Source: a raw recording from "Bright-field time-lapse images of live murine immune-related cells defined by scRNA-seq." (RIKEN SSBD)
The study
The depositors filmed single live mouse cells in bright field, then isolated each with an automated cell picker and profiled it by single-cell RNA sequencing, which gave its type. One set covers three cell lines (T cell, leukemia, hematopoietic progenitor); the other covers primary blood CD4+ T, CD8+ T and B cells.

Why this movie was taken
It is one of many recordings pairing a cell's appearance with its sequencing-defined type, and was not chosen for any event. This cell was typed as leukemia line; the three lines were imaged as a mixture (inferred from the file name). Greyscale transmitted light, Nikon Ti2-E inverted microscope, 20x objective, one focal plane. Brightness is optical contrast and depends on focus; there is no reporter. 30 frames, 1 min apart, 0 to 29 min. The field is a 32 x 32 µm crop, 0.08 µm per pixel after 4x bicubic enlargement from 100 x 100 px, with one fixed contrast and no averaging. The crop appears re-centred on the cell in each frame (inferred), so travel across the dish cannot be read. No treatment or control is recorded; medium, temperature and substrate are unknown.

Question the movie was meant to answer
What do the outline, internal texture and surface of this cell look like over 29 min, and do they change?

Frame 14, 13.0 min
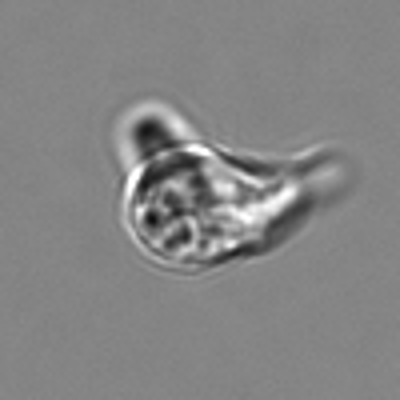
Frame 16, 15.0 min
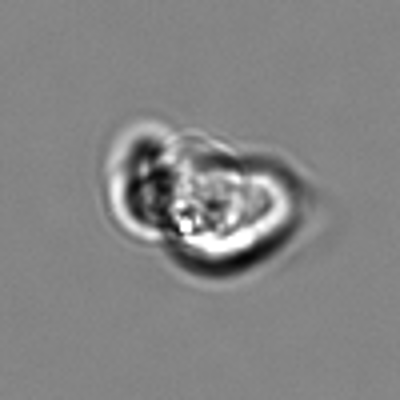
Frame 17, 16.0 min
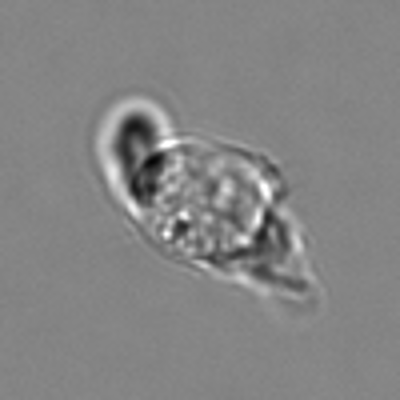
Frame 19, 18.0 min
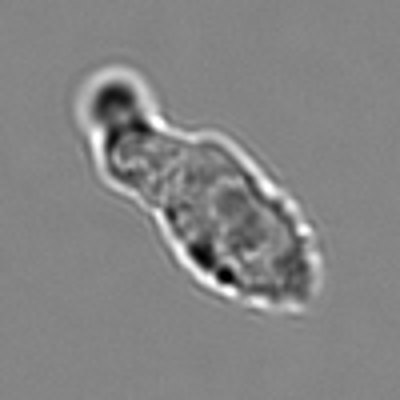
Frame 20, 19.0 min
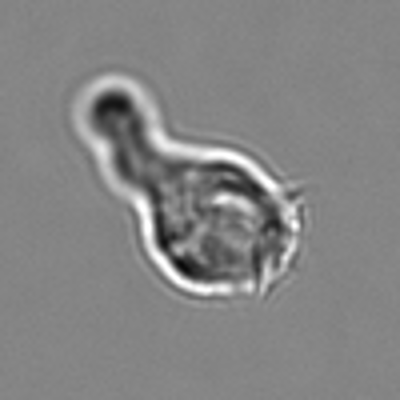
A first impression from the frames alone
Fronts repeatedly reverse edge contrast while the lobe never does, suggesting that they rise or dip out of plane. Seen: the lobe keeps a bright outer halo and dark interior throughout. At 14-15 min the flank front has a dark outer band with a bright band inside it, as does the round knob at 24 min, and similar dark outer bands edge parts of the body at 22-23 min and the far edge at 26 min. Known: bright-field edge contrast changes sign across focus. Inference: because the lobe's halo hardly changes in the same frames, a stage focus shift is a poor explanation, and the fronts probably lie at another height from the lobe. The cell may be exploring in three dimensions about its tether, so some 'shortening' in projection may be tilting. Whether the lobe is below or above the focal plane is unknown. If it is below, it could be stuck to the dish with the body standing up from it. If it is above, the anchor must lie elsewhere, for example under the stalk.

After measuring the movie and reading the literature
Cell's front probably rises above its low lobe
In one leukemia cell, six of 30 one-minute frames show the front with the dark-rim, bright-centre look expected above the focal plane while a narrow lobe keeps the opposite look in all 30, so the front probably lifts at times; no focus stack was taken to prove it.

A crawling leukemia cell is usually pictured flat on the dish. In this one cell, parts of the front seem at times to sit higher than the rest. No focus stack exists, so this is inferred from how the edges look.

What is seen: a narrow lobe has a dark interior and bright halo at every sampled point in 30 of 30 frames. In 6 of 30 frames, in two episodes (13-15 and 22-26 min), other parts of the outline show the opposite look, bright inside and dark outside. In those frames 33% of the outline far from the lobe is strongly dark-edged, against 6% in the rest; for the lobe it is 0% in both. The count depends on the cutoff: 14 frames with a looser one, 1 with a stricter one. Frame 15 just misses, frame 26 within the second episode is not reversed, and in frame 23 it is mainly the middle body that is reversed.

Enlargement and display clipping cannot reverse one part of a cell and spare another, and frames were not averaged. A stage focus shift alone is unlikely: both signs occur together, and the lobe's halo differs by only 2% between reversed and other frames, whereas a 1 um shift should change it by roughly 15-40% in simulation.

Which way is up? In plate9_95 one cell looks reversed while overlapping neighbours and ordinary when beside them. With the dish below, it was most simply on top. A simulation agrees, reversed meaning above focus, in 10 of 12 optical settings; two were unreadable. It also warns that rim sign misleads exactly at focus and far from it. A tall dome resting on the dish could also explain some frames.

What is untested: that the lobe grips the dish, that the cell explores around a tether, and that shortening is tilting. Length falls as reversal rises (rho -0.59), but the trend persists without the reversed frames (-0.47), rounding would give it too, and two of three other movies show the opposite sign.

A similar reversed front over a bright-halo rear appears in 1 of 5 other movies, leukemia plate8_62. Leukemia plate14_86, with a similar lobe, has none, nor does the progenitor cell; the T cell passes once in a different configuration. Nothing can be said about the leukemia line as a group.

The record does not mention it, and no source paper was found. The nearest known result is HL-60 cells, most of whose pseudopodial sheets project into the medium without touching the coverslip (PMC5614560); Dictyostelium does similar things (PMC3305346). What remains new is a candidate example with an internal height reference, and a caution about reading length from one focal plane.

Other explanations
Stage focus shift alone (about 5%): against, mixed signs in one frame and a lobe value differing by only 2%. A small shift may still contribute, because parts near focus flip first.
Thickness or curvature alone (about 7%): against, in simulation they change strength, not sign, at moderate defocus. For, a tall dome resting on the dish would put its rim above focus without lifting off. This is not excluded for frame 27 or for the middle-body edge in frame 23.
Exact-focus fringe (about 3%): weak dark edges of thin fronts, such as those added at the -30 threshold, may be this; it does not explain interiors at +89 to +123.
Fronts below and lobe above (about 5%): against, calibrator and simulation.
Refractive-index change or bleb (about 2%): expected to lower contrast; contrast here is strong.
Overlying second cell or debris (about 2%): reversed parts are continuous with the body and become ordinary fronts in the next frame.
Processing artefact (under 2%): 4x bicubic enlargement, fixed contrast and clipping can alter amplitude and add slight ringing, but cannot reverse sign in one part of a cell and not another. There is no frame averaging.
For shortening: rounding up instead of tilting is not separated (see tried_and_rejected).

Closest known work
Nearest: PMC5614560 (opened passages). Light-sheet imaging of human HL-60 neutrophil-like leukemia cells: on coverslips most pseudopodial sheets project into the medium without touching the surface. Same: leukocyte-type fronts off a flat surface. Differs: fluorescence 3D, thin sheets, no persistent low lobe.
PMC3305346 (opened passages). Dictyostelium: 4 of 14 large protrusions in one movie retract before touching the surface; cells adhering only at the back swing over a cliff. Same: free front with rear held. Differs: species, reflection microscopy, engineered cliff.
PMC3928359 (opened passages). Bright-field phase objects change from negative to positive through focus. Same optical principle; no motile cell.
PMC3212573 (opened by keyword; only its reference list matched) and PMC7425996 (opened by keyword; no match) did not test it.
Left as new: only a candidate example in one or two mouse leukemia-line cells, with a constant bright-halo lobe or rear as internal height reference.

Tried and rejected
Tilt as the cause of shortening: could not be tested. Length and strong-dark fraction correlate (rho -0.59; area -0.66; n = 30 autocorrelated frames; none of 27 circular shifts of length was as low). The correlation survives removing a time trend (partial -0.60; area -0.68). But: without the 6 reversed frames rho is still -0.47; the six shortest frames (6, 12-16) include only 2 of the 6 reversed; mean length of reversed frames is 21.7 um against 24.1 +/- 2.7 um; a bright halo itself widens the outline; and rounding predicts the same. Other movies: -0.47 in plate8_62 (only 4% of shifts as low), but +0.28 in plate14_86 and +0.39 in plate12_41. So tilting is only suggested.
Lobe anchored to the dish: cannot be tested, because the crop is re-centred and no landmark is visible. Faint trailing strands in plate14_86 and plate8_62 are no test.
Rim sign as a height ruler: rejected.
Automatic lobe seed in frame 16 missed the lobe; redone by hand.
Lobe halo width as a focus signal: 1.04 against 1.03 um, no change.

